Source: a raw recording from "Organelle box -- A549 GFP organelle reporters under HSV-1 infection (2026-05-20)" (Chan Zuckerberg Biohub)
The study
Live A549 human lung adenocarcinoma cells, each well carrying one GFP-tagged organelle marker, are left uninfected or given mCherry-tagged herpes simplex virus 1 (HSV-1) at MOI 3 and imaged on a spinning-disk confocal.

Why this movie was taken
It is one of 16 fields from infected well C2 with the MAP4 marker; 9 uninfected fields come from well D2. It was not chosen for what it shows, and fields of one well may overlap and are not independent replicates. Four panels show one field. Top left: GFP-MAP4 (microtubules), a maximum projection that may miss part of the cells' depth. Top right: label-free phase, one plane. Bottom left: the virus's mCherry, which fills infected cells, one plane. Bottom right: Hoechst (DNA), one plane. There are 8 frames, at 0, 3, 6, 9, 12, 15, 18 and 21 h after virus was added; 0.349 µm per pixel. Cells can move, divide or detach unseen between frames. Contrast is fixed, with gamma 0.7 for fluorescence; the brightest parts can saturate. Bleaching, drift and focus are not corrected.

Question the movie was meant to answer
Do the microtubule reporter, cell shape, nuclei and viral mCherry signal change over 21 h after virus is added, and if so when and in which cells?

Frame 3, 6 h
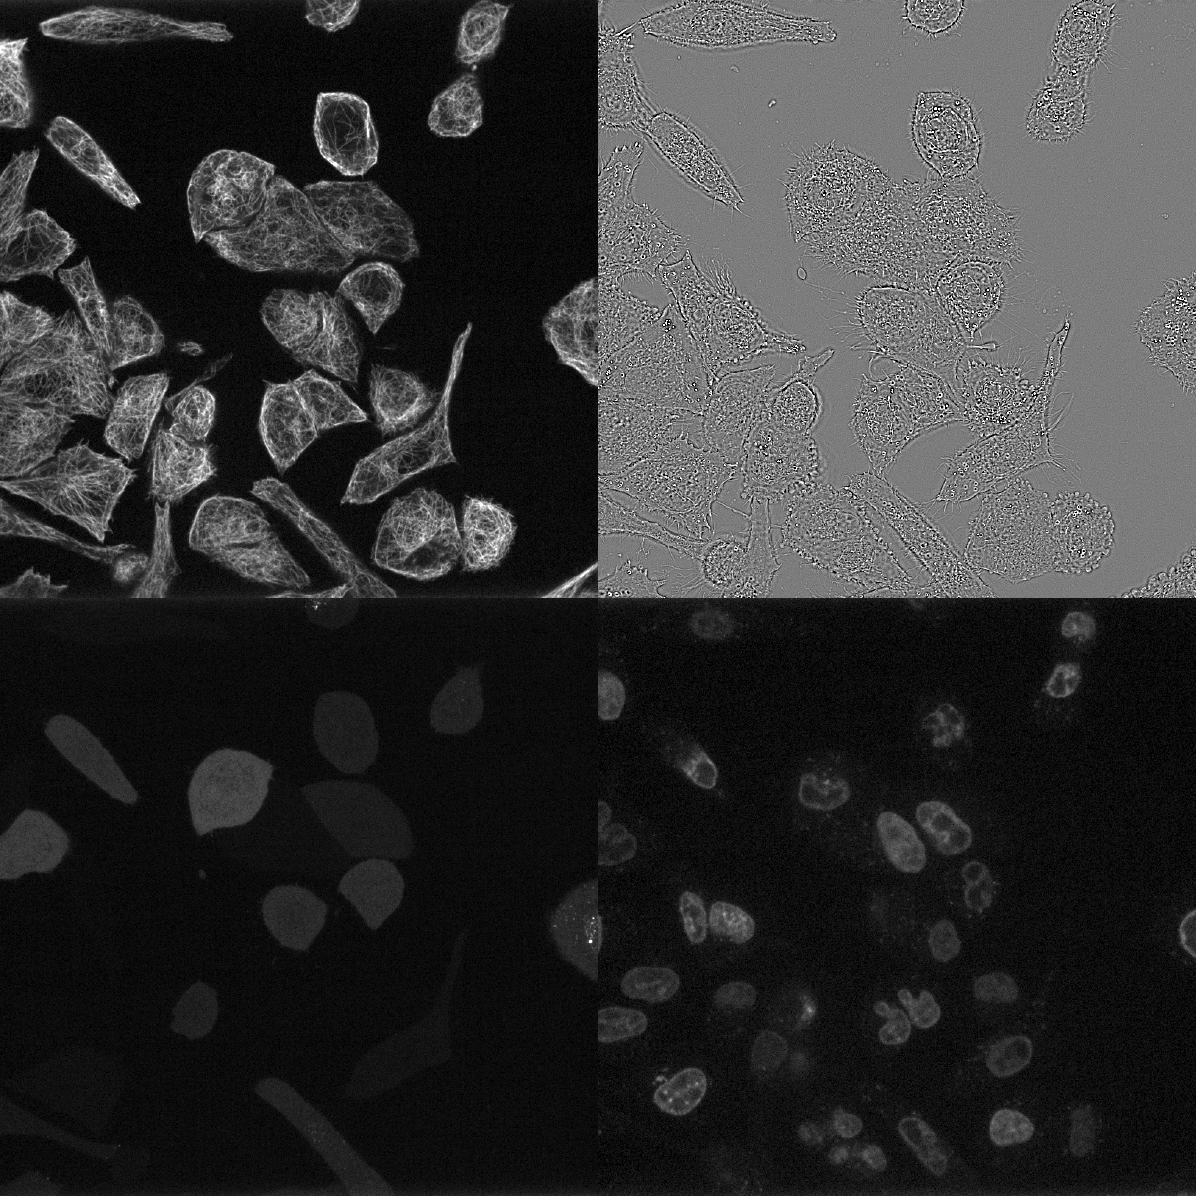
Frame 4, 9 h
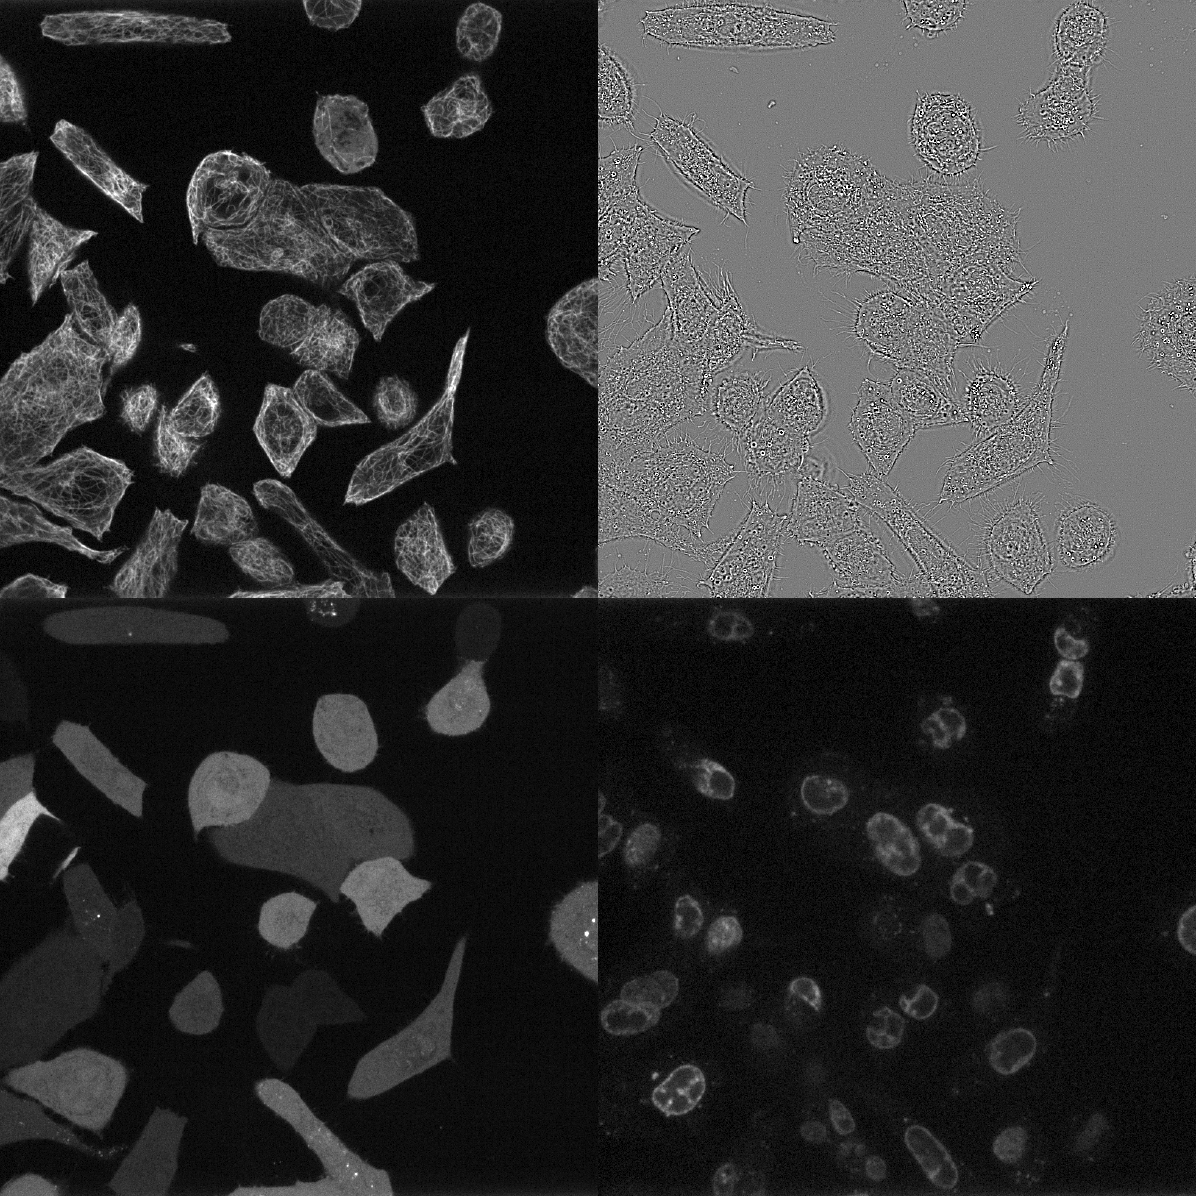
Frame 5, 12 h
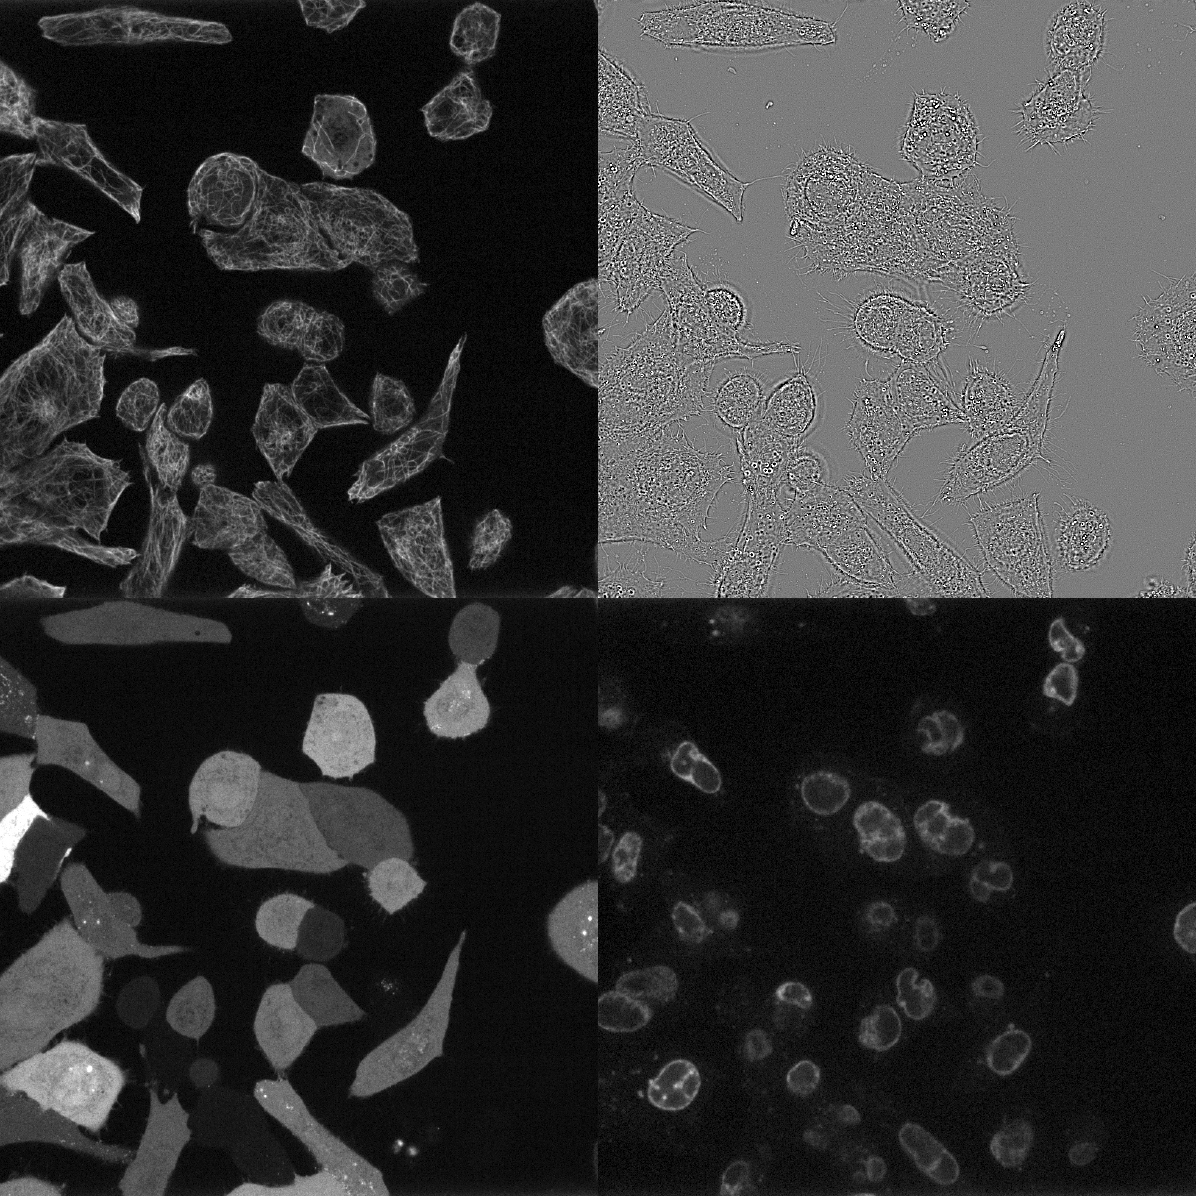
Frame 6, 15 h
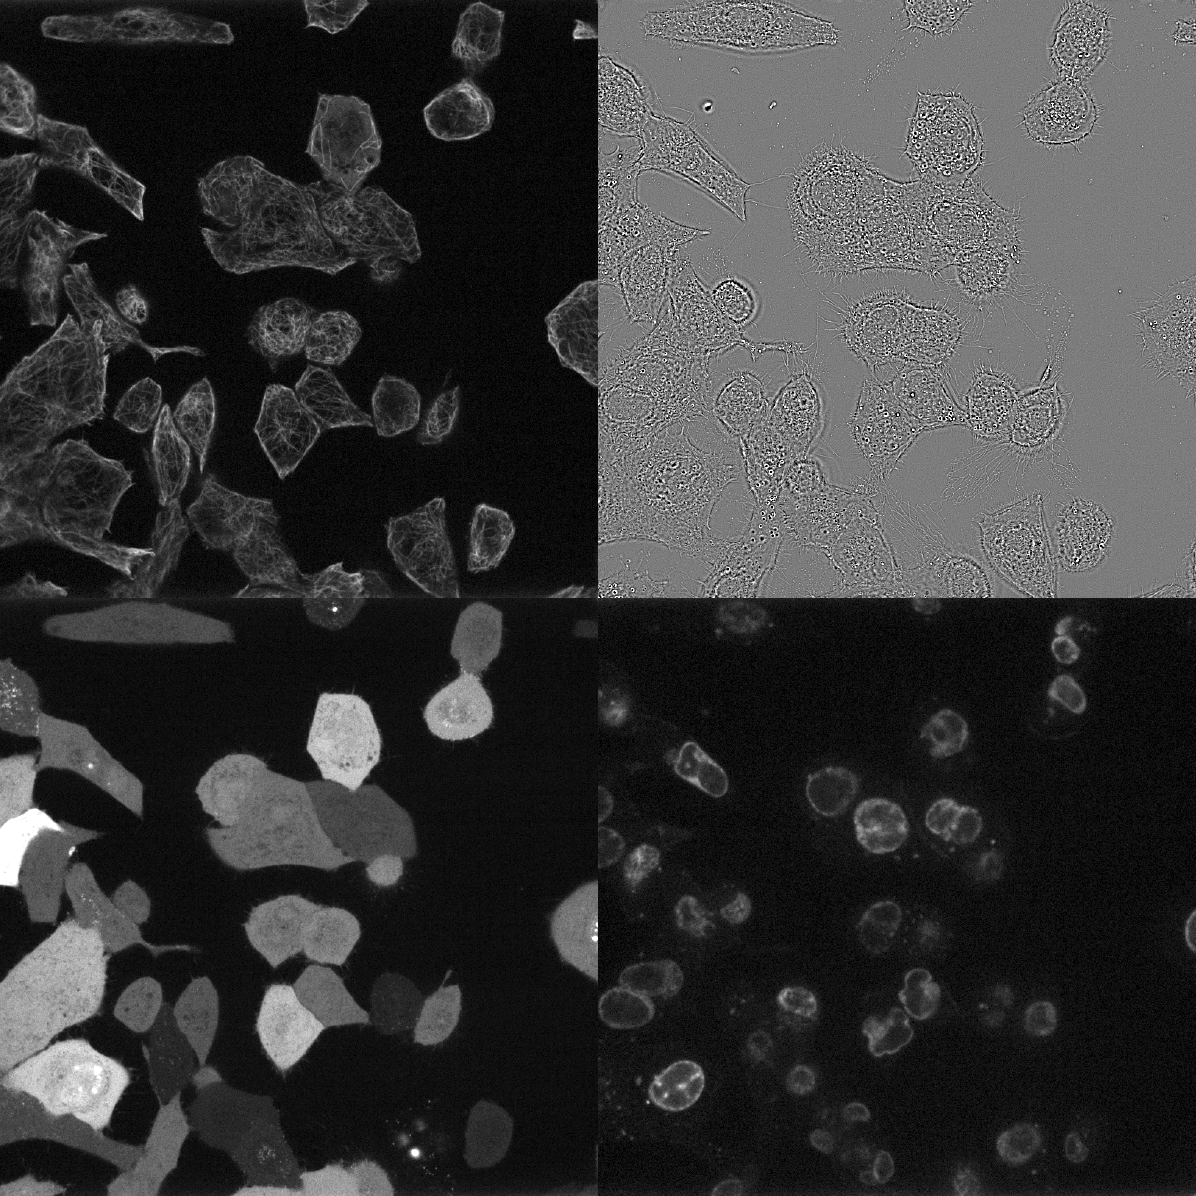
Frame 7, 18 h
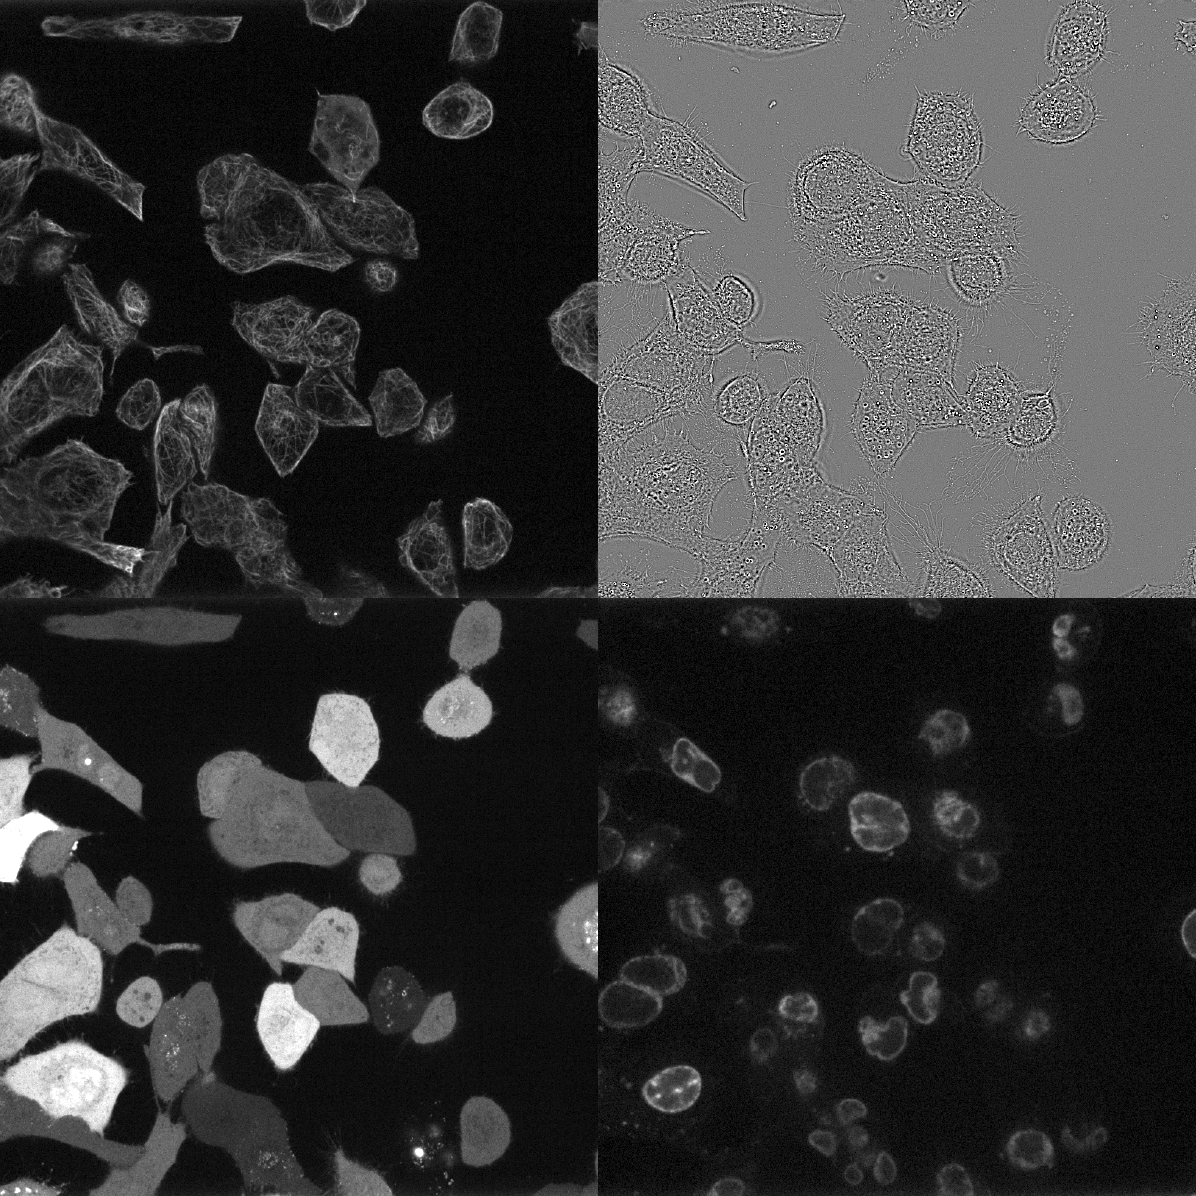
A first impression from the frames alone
A recurring 'puncta without fill' state: several cells concentrate mCherry in bright spots while their cytoplasm stays nearly dark. Seen: the notes describe one lower-right cell with puncta and no fill, but it is not alone. The upper-edge cell shows puncta in a very dim body by 6 h and stays dim to 21 h. A left-edge cell has dim fill with puncta from about 12 h. A cell right of the lower group shows puncta at 12 h, before faint fill at 15 h, and more puncta by 21 h. The lower-right cell's puncta increase strongly by 21 h and its Hoechst forms a rim. Known: mCherry resists acid and proteolysis, so it persists in lysosomes. Inference: these cells may take up neighbours' mCherry, or express the reporter weakly and send it to autophagy or lysosomes. Puncta by 6 h in one cell, before much shrinkage or debris, make uptake alone less comfortable. If cell-autonomous, this could mark cells that restrict or clear viral protein. Bright cells also hold some puncta, which are harder to see against the fill.

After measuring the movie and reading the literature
Viral reporter spots often sit in nuclei
In herpes-infected lung cells, the red viral reporter forms bright spots as well as an even glow; in the most spotted cells they usually lie at the nucleus and most such cells also glow, which fits viral protein clumps better than swallowed or destroyed reporter, though the cause was not tested.

Not tested, because the data cannot: no lysosome, autophagy or capsid marker, no mCherry z-stack, no genotype. Channel registration was not measured. The cause below is inference.

The first reader saw bright mCherry spots in weakly labelled cells and suggested lysosomes, from uptake or autophagy. The spots are real in 4 of 4 named cells. Two uninfected fields had none at 776 nucleus-observations, and infected fields had 1-6 strays per frame at 0-3 h. Spots recur in three of three other infected fields, from the same well.

'Puncta without fill' as a shared state does not hold: three of the four cells filled in, and only the lower-right cytoplasm stayed near background (26 over 19), while its nucleus brightened. Among positive nuclei, fill and spot number are weakly linked (rho -0.08 to -0.21), and bright fill hides spots (recall 37/37 to 8/21), so the preference for dim cells is at least partly a visibility effect.

Location is more informative. In cells with at least four spots, most were nuclear in 94 of 119 cell-frames, which repeat the same cells; at 6 h 74 of 90 spots were nuclear, with nuclei 46% of measured area. In the lower-right cell 63-92% of excess mCherry lay inside the nuclear outline from 12 to 21 h. Counting against a general claim, only 1089 of 2247 detected spots in all cells and frames fall in nuclear masks, and the four-spot rule ignores spots more than 14 pixels away. Spots also showed no preference for Hoechst-dark zones, so replication compartments are not shown.

Could processing create this? mCherry and Hoechst are single planes, so projection did not create the overlap, but a vesicle above the nucleus within the optical section is possible. Gamma and saturation affect spot sizes and hide spots in bright cells; they do not create spots absent from controls.

Punctate cells gained diffuse mCherry at similar rates in four of five overlapping comparisons; 12-18 h was slower (p=0.010, uncorrected), and four of five medians were lower. Slight slowing is not excluded; clearance is not shown.

Best explanation, about 55%: in strongly punctate cells, nuclear assemblies or aggregates of an mCherry-bearing viral product on top of diffuse reporter. Fluorescent VP26 viruses do this (PMC3432071); here the construct is unnamed, so this is resemblance only. What remains new is coexistence with a filler signal and one nearly fill-free cell, too little to establish a mixed stock. Staining for VP5, ICP8 and LAMP1, or sequencing, would decide.

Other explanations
1. Uptake of neighbours' mCherry into lysosomes: about 13% as main cause. Needed: co-culture and LAMP1, not possible here. Against: nuclear excess; onset at 6 h when few cells are bright. For: cytoplasmic and ring-like spots; 52% of all spots outside nuclear masks. Distance to bright neighbours was not measured.
2. Autophagy or clearance of viral protein (restricting cells): about 12%. Needed: LC3, not available. Punctate cells with fill 30-240 gained fill by 2.9 vs 3.5 fold (6-9 h), 2.0 vs 2.2 (9-12 h), 4.8 vs 4.3 (6-12 h), 2.5 vs 3.1 (9-15 h), all p>0.3, and 1.4 vs 2.1 (12-18 h, p=0.010 uncorrected). Four of five point to slower gain, so a modest slowing is not excluded. These intervals overlap.
3. Autofluorescence, bleed-through or inoculum debris: about 3%. Controls and 0-3 h frames nearly empty.
4. No single cause (nuclear aggregates plus virions, debris or vesicles outside): about 17%; fits the 1089 of 2247 split.
Within the best explanation, undecided: (a) mixed or recombined stock with fused and soluble mCherry: for, one lower-right cell; against, one cell only, no genotype, nuclear haze present. (b) aggregation of a single reporter: simpler for cells with both states, poor for the lower-right cell.

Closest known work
Nearest: PMC3432071 (opened). Fluorescent VP26 HSV-1 forms nuclear aggregates in 25% of nuclei at 6 h and 70% at 10 h (GFP-VP26), with cytoplasmic capsid dots. Same: nuclear foci from 6 h, cell-to-cell variation, dots outside. Differs: known capsid fusion, fixed Vero cells, no diffuse filler in passages read. Left as new: only that such foci coexist with a diffuse 'filling' mCherry in live A549 cells, with one nearly fill-free cell.
PMC4664988 (passages): review of 'assemblons' with VP26 fusions and recombination between fluorescent proteins; no fill/puncta classes in passages read.
PMC5138200 (passages): limited genomes expressed per cell, shown with mixed colours by design; background for the mixed-stock idea.
PMC5977239 (passages): earlier FP-VP26 viruses aggregated, some reverted to non-fluorescent; itself a stable HSV-2.
PMC7948757 (passages): dual-reporter staging of HSV-1; differs, no puncta-without-fill.
PMC5676043 (passages): host-protein nuclear foci in infection, not a viral reporter.
PMC2752995 (abstract only): nuclear VICE domains with putative misfolded proteins.

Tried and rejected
A first spot detector marked cell edges and was discarded; a second version returned no output; the ring-based detector was kept and checked with injected spots. Two runs stopped on formatting errors and were repeated. A preference for Hoechst-dark zones was tested and not found. Slower reporter gain in punctate cells was tested: one of five overlapping intervals p=0.010, uncorrected. Nuclear segmentation missed the lower-right nucleus at 9 h in part and at 15 h (detector then scored 0 of 17 spots nuclear), so a hull was used. At 9 h the hull held 0 excess and 36k lay outside, probably a bright neighbour in the box; that neighbour was not masked at other times either.

